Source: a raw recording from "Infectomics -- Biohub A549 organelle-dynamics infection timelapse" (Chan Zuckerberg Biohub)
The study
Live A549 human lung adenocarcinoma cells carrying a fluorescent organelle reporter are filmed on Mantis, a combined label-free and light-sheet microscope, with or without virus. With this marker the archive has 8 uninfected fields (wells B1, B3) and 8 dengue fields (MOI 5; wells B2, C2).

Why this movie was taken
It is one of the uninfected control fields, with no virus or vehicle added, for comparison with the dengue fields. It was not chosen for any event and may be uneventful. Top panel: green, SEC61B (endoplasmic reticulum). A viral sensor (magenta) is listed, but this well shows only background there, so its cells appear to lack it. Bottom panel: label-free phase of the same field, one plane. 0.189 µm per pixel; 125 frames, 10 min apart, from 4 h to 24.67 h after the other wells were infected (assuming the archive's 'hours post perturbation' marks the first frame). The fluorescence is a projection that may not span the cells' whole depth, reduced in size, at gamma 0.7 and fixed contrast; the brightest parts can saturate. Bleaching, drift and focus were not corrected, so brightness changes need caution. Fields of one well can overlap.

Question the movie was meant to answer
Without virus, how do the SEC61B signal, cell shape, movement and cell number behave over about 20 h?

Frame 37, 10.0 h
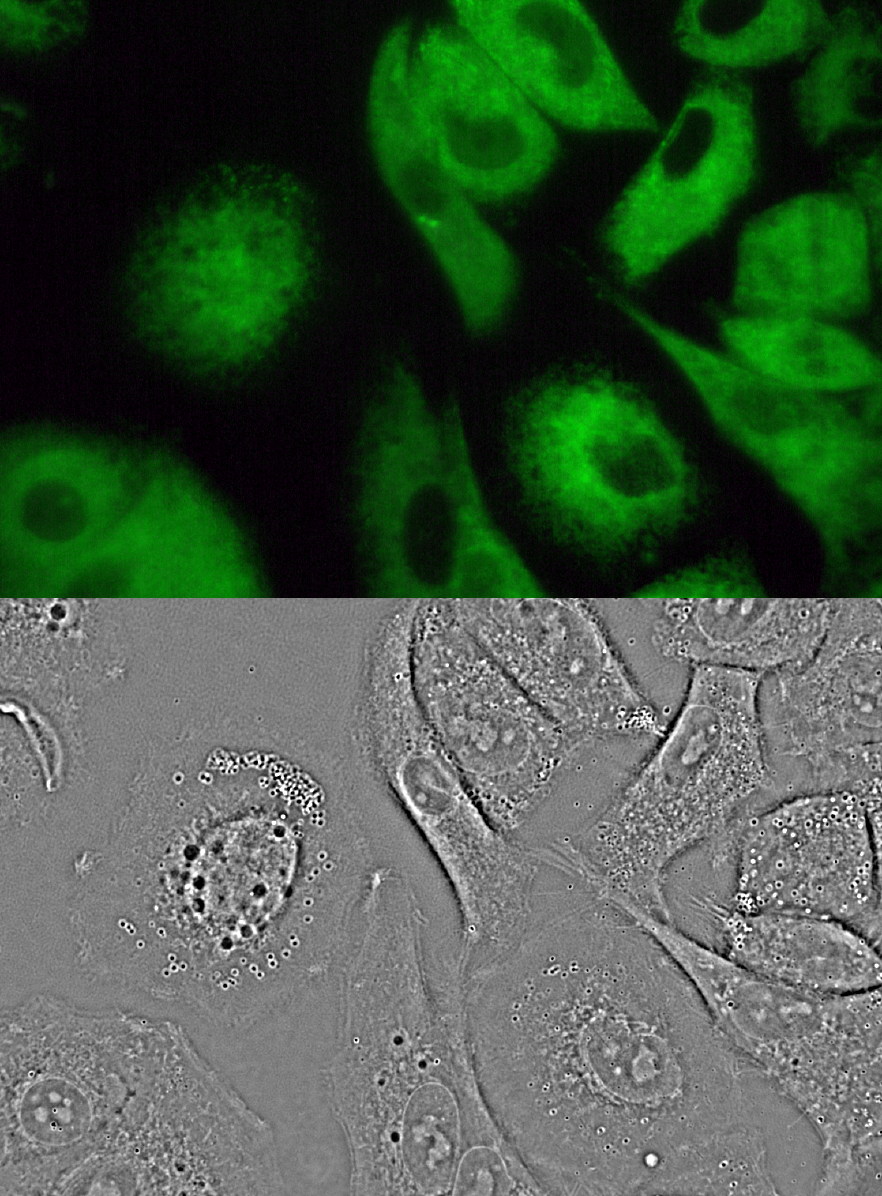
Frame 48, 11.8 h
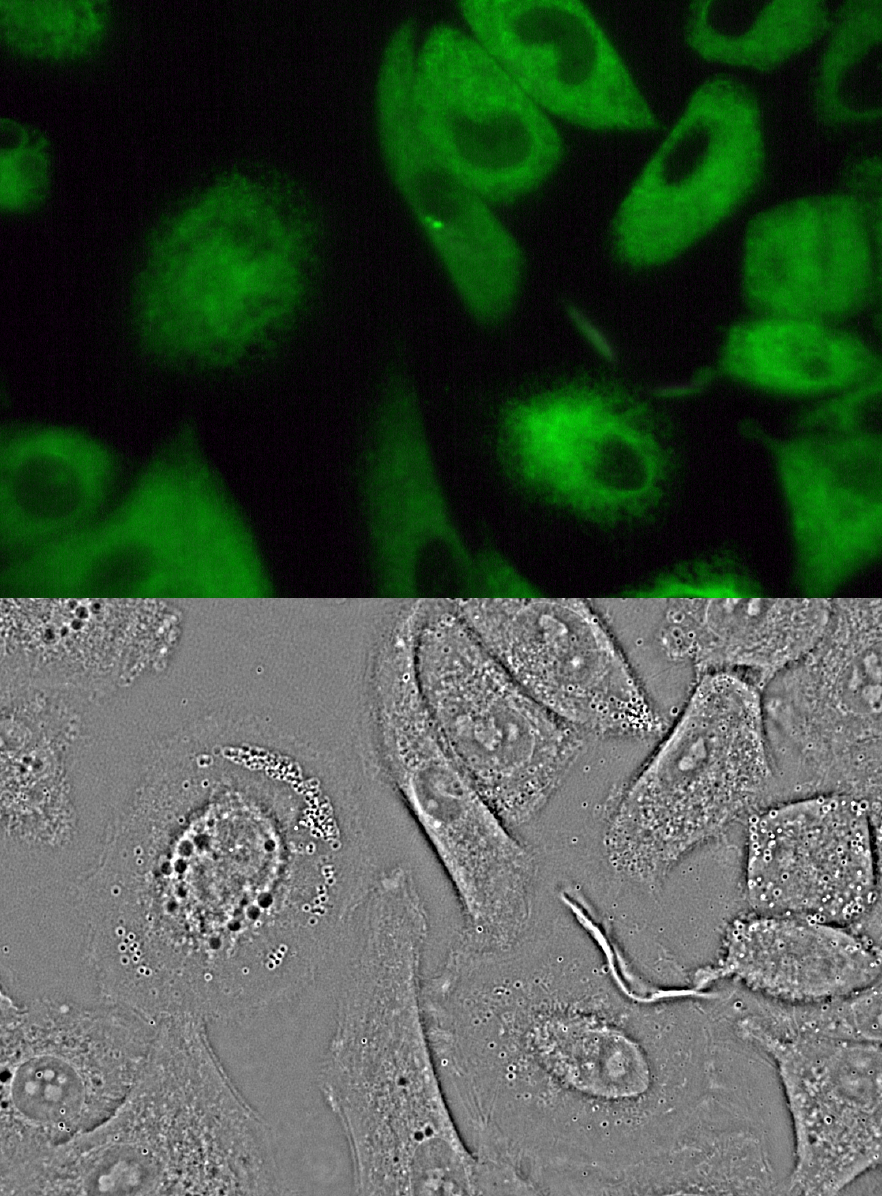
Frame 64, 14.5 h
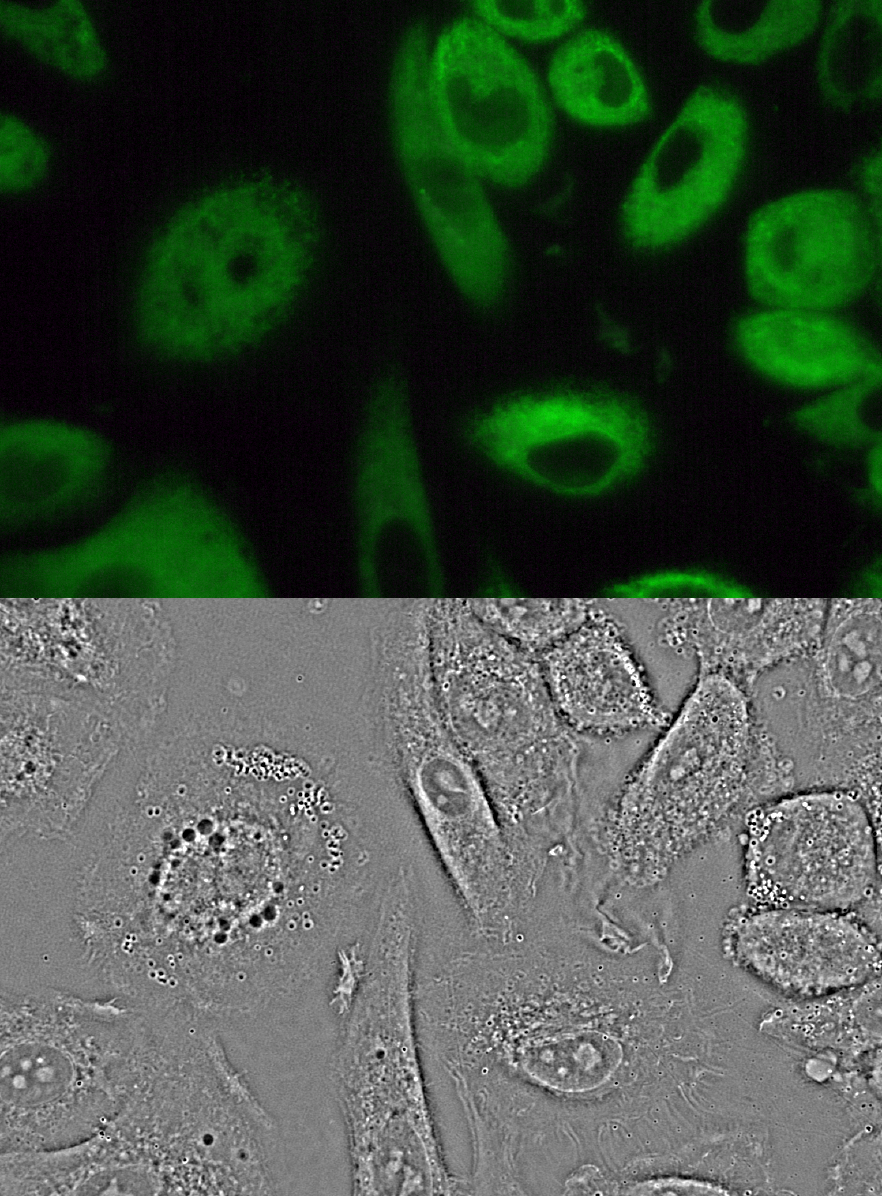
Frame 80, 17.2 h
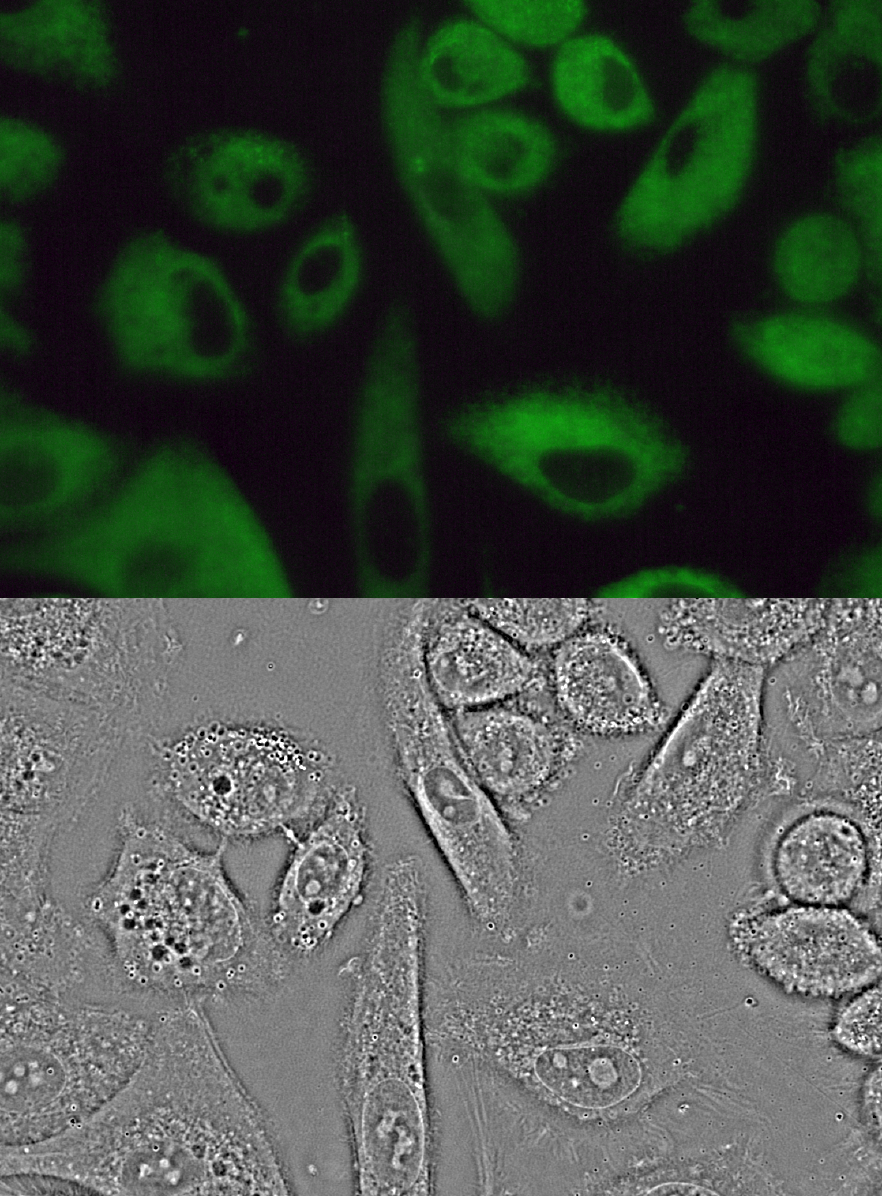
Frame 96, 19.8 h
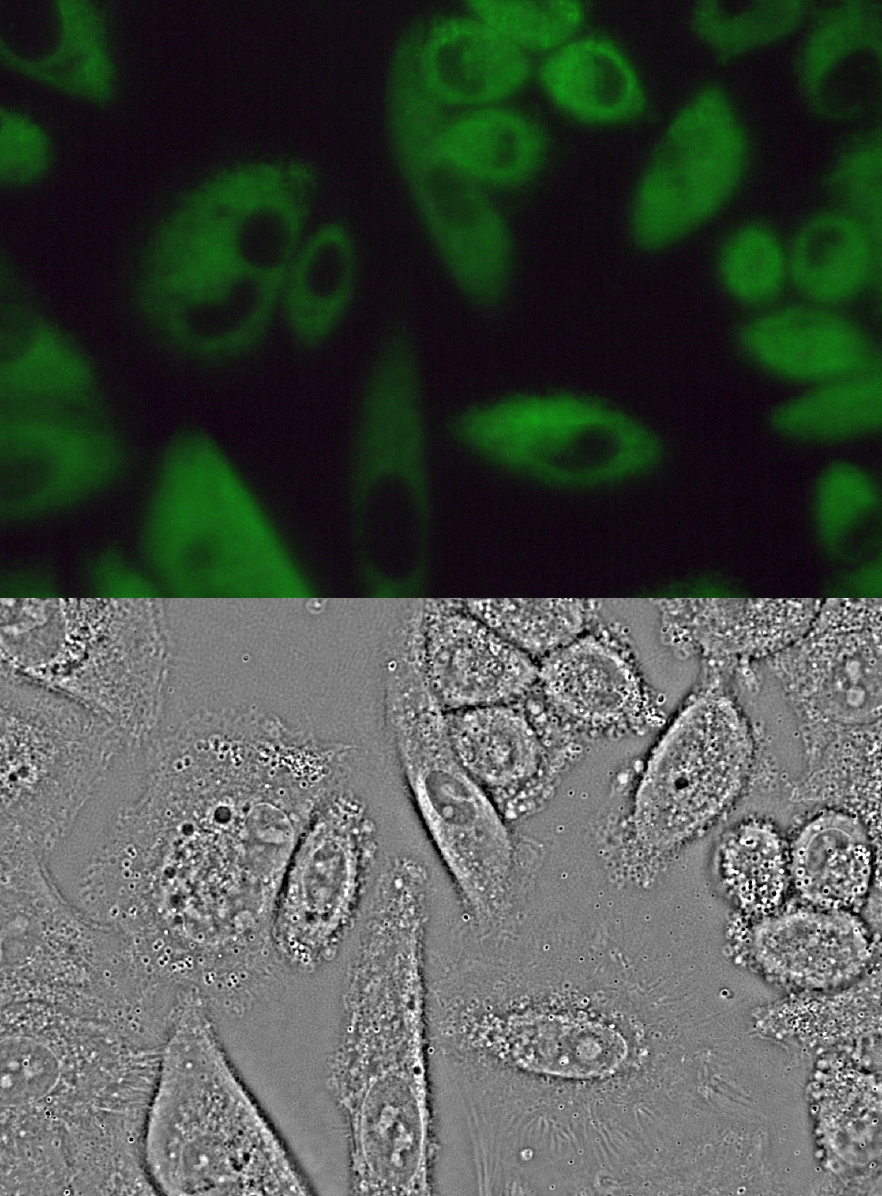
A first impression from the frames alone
An uninfected cell with two SEC61B-poor compartments divides in one step into three. The frames show the cell rounding on retraction fibres at 15.3 h, a three-armed ER-free figure at 15.5 h, and three cells with SEC61B-rimmed nuclei by about 16 h; at 16.3 h a refractile junction lies between them. Other work links tripolar spindles to extra centrosomes and tetraploidy. It is inference that the two compartments seen intermittently before division (4.0, 6.7, 14.5 h) were two nuclei. If they were, this follows a probable binucleate cell into tripolar division, with the ER sorted unequally among three daughters.

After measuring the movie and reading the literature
Cell splits into three, two pieces rejoin, die
In one uninfected lung cancer cell, a single division made three unequal daughters; about 1.5 hours later two of them joined into one cell with two nucleus-like spaces, which broke up about seven hours after that while the third was still intact.

No marker for DNA, spindle poles, centrosomes or plasma membrane exists here, and no z-stack was available, so the cause and mechanism below are untested. The event is one cell: 1 clear three-way division in 6 movies.

A dividing cell normally builds two poles and makes two daughters. A cell that earlier failed to split may carry doubled chromosomes and extra centrosomes, and may build three poles. That is the best reading.

Seen: an isolated, vesicle-rich uninfected cell rounds at 15.2-15.3 h. The ER-free zone becomes triangular, then Y-shaped at 15.5 h. By 15.83 h a three-way furrow separates three bodies, and at 16.0 h each has a SEC61B-rimmed void. Single-plane phase and the fluorescence projection agree, so projection did not create the three cells. Daughters hold about 50, 30 and 20% of both signal and area. The projection does not conserve total signal, so these shares are approximate; they give no evidence of selective ER sorting.

The probable binucleate origin is inference. Two voids appear at 4.0, 6.3-7.0 and 14.3-15.0 h, but intermittently and often unequal. The rounded cell is 28 µm across against 17-25 µm for five comparators; three of these are from a dengue field, and the only same-well one, 24.6 µm, is not much smaller. A two-void cell elsewhere divided into two.

The first reader missed the second half. From 17.33 h the ER of the two larger daughters becomes continuous: the path measure rises from below 0.1 to 0.5-0.7, while links to the third stay at or below 0.18 through frame 95. Later values fail, because separate cells then score high too. The phase boundary vanishes, leaving one cell with two voids. Thin bridge-like lines suggest a furrow that never sealed (inference). From 24.33 h, seven hours after first contact, the merged cell rounds and fragments, as in apoptosis; the third is intact at 24.67 h. Death cannot be attributed to merging: one case, 20 min of further follow-up, and blebbing deaths occur in other movies.

Other divisions, roughly 25-30, looked two-way at coarse sampling; this is not a rate, and no comparison with dengue is possible. A field-edge cell in the same well may be related.

The record has no paper. The nearest paper opened, PMC4891019, describes a multinucleated cell dividing into three that fuse to two, after chrysotile. CIN-seq (PMC13325660) reports spontaneous tripolar mitosis with cytokinesis failure. What remains is an untreated-A549 example with an ER marker: a known process, clearly filmed once.

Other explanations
1. Two-way division with a neighbour arriving: about 2%; parent isolated, three-way furrow within one frame.
2. Sequential divisions: about 2%; three bodies appear between frames 71 and 72, though steps within 10 min are unseen.
3. Focus, projection or display artefact: about 1% for three cells, since fluorescence projection and single-plane phase agree. Shares and void areas are more exposed to it.
4. Bilobed nucleus or vacuoles instead of two nuclei: about 30%; voids intermittent, phase does not resolve nuclei before division.
5. Extra centrosomes without genome doubling: about 25%; no marker.
6. Two daughters overlap without merging: about 5%; continuity rises for T-L only, the phase boundary disappears and they die as one body. Overlap in a projection could raise continuity, so phase is needed for this.
7. Light-induced mitotic error: cannot be excluded; all movies share the imaging.

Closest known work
PMC4891019 (Cortez 2016; passages opened): nearest. Figure 3F caption: a multinucleated RPE-1 cell enters multipolar mitosis and divides into three cells that fuse to give two daughters; in Figure 3E two of three also fuse. Text: multipolar mitoses often end in fusion and new multinucleated cells. Same sequence. Differs: chrysotile-treated RPE-1/LC-HK2, no ER marker. Left as new: only an untreated-A549 example with ER signal, n=1.
PMC13325660 (CIN-seq; passages opened): spontaneous tripolar mitosis, about 1-2% in MCF10A, with polyploidy attributed to cytokinesis failure during or after it (its Figure S8, not seen). Differs: 99.4% survival of tripolar cells.
PMC5355243 (passages opened): binucleated HBEC cell divides three ways into aneuploid daughters.
PMC6721694 (passages opened): polyploid cells from cytokinesis failure or fusion divide multipolarly after heat; cites binuclear HeLa mostly giving 3-4 daughters.
PMC2289843 (passages opened): unequal chromosome segregation in tripolar divisions.
Telentschak 2015 (glioblastoma): seen only as a reference in a check, not opened.

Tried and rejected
A check's daughter table dropped the top daughter (centroid filter); replaced by a check. Mitotic-size masks leaked for main 71, other2 67, other4 33, other3 69 and other5 78 and were discarded, leaving five comparators, a small mixed set. ER continuity after frame 100 rejected because separate cells also score high. Suspected three-way divisions in other2 (frames 38-41, 67-69) proved to be neighbouring two-way divisions. The 10-min comparator gallery was computed but never displayed, so it is not evidence. Selective ER sorting is not supported: signal share tracks area. First draft said death came six hours after rejoining; it is seven (17.33 to 24.33 h).

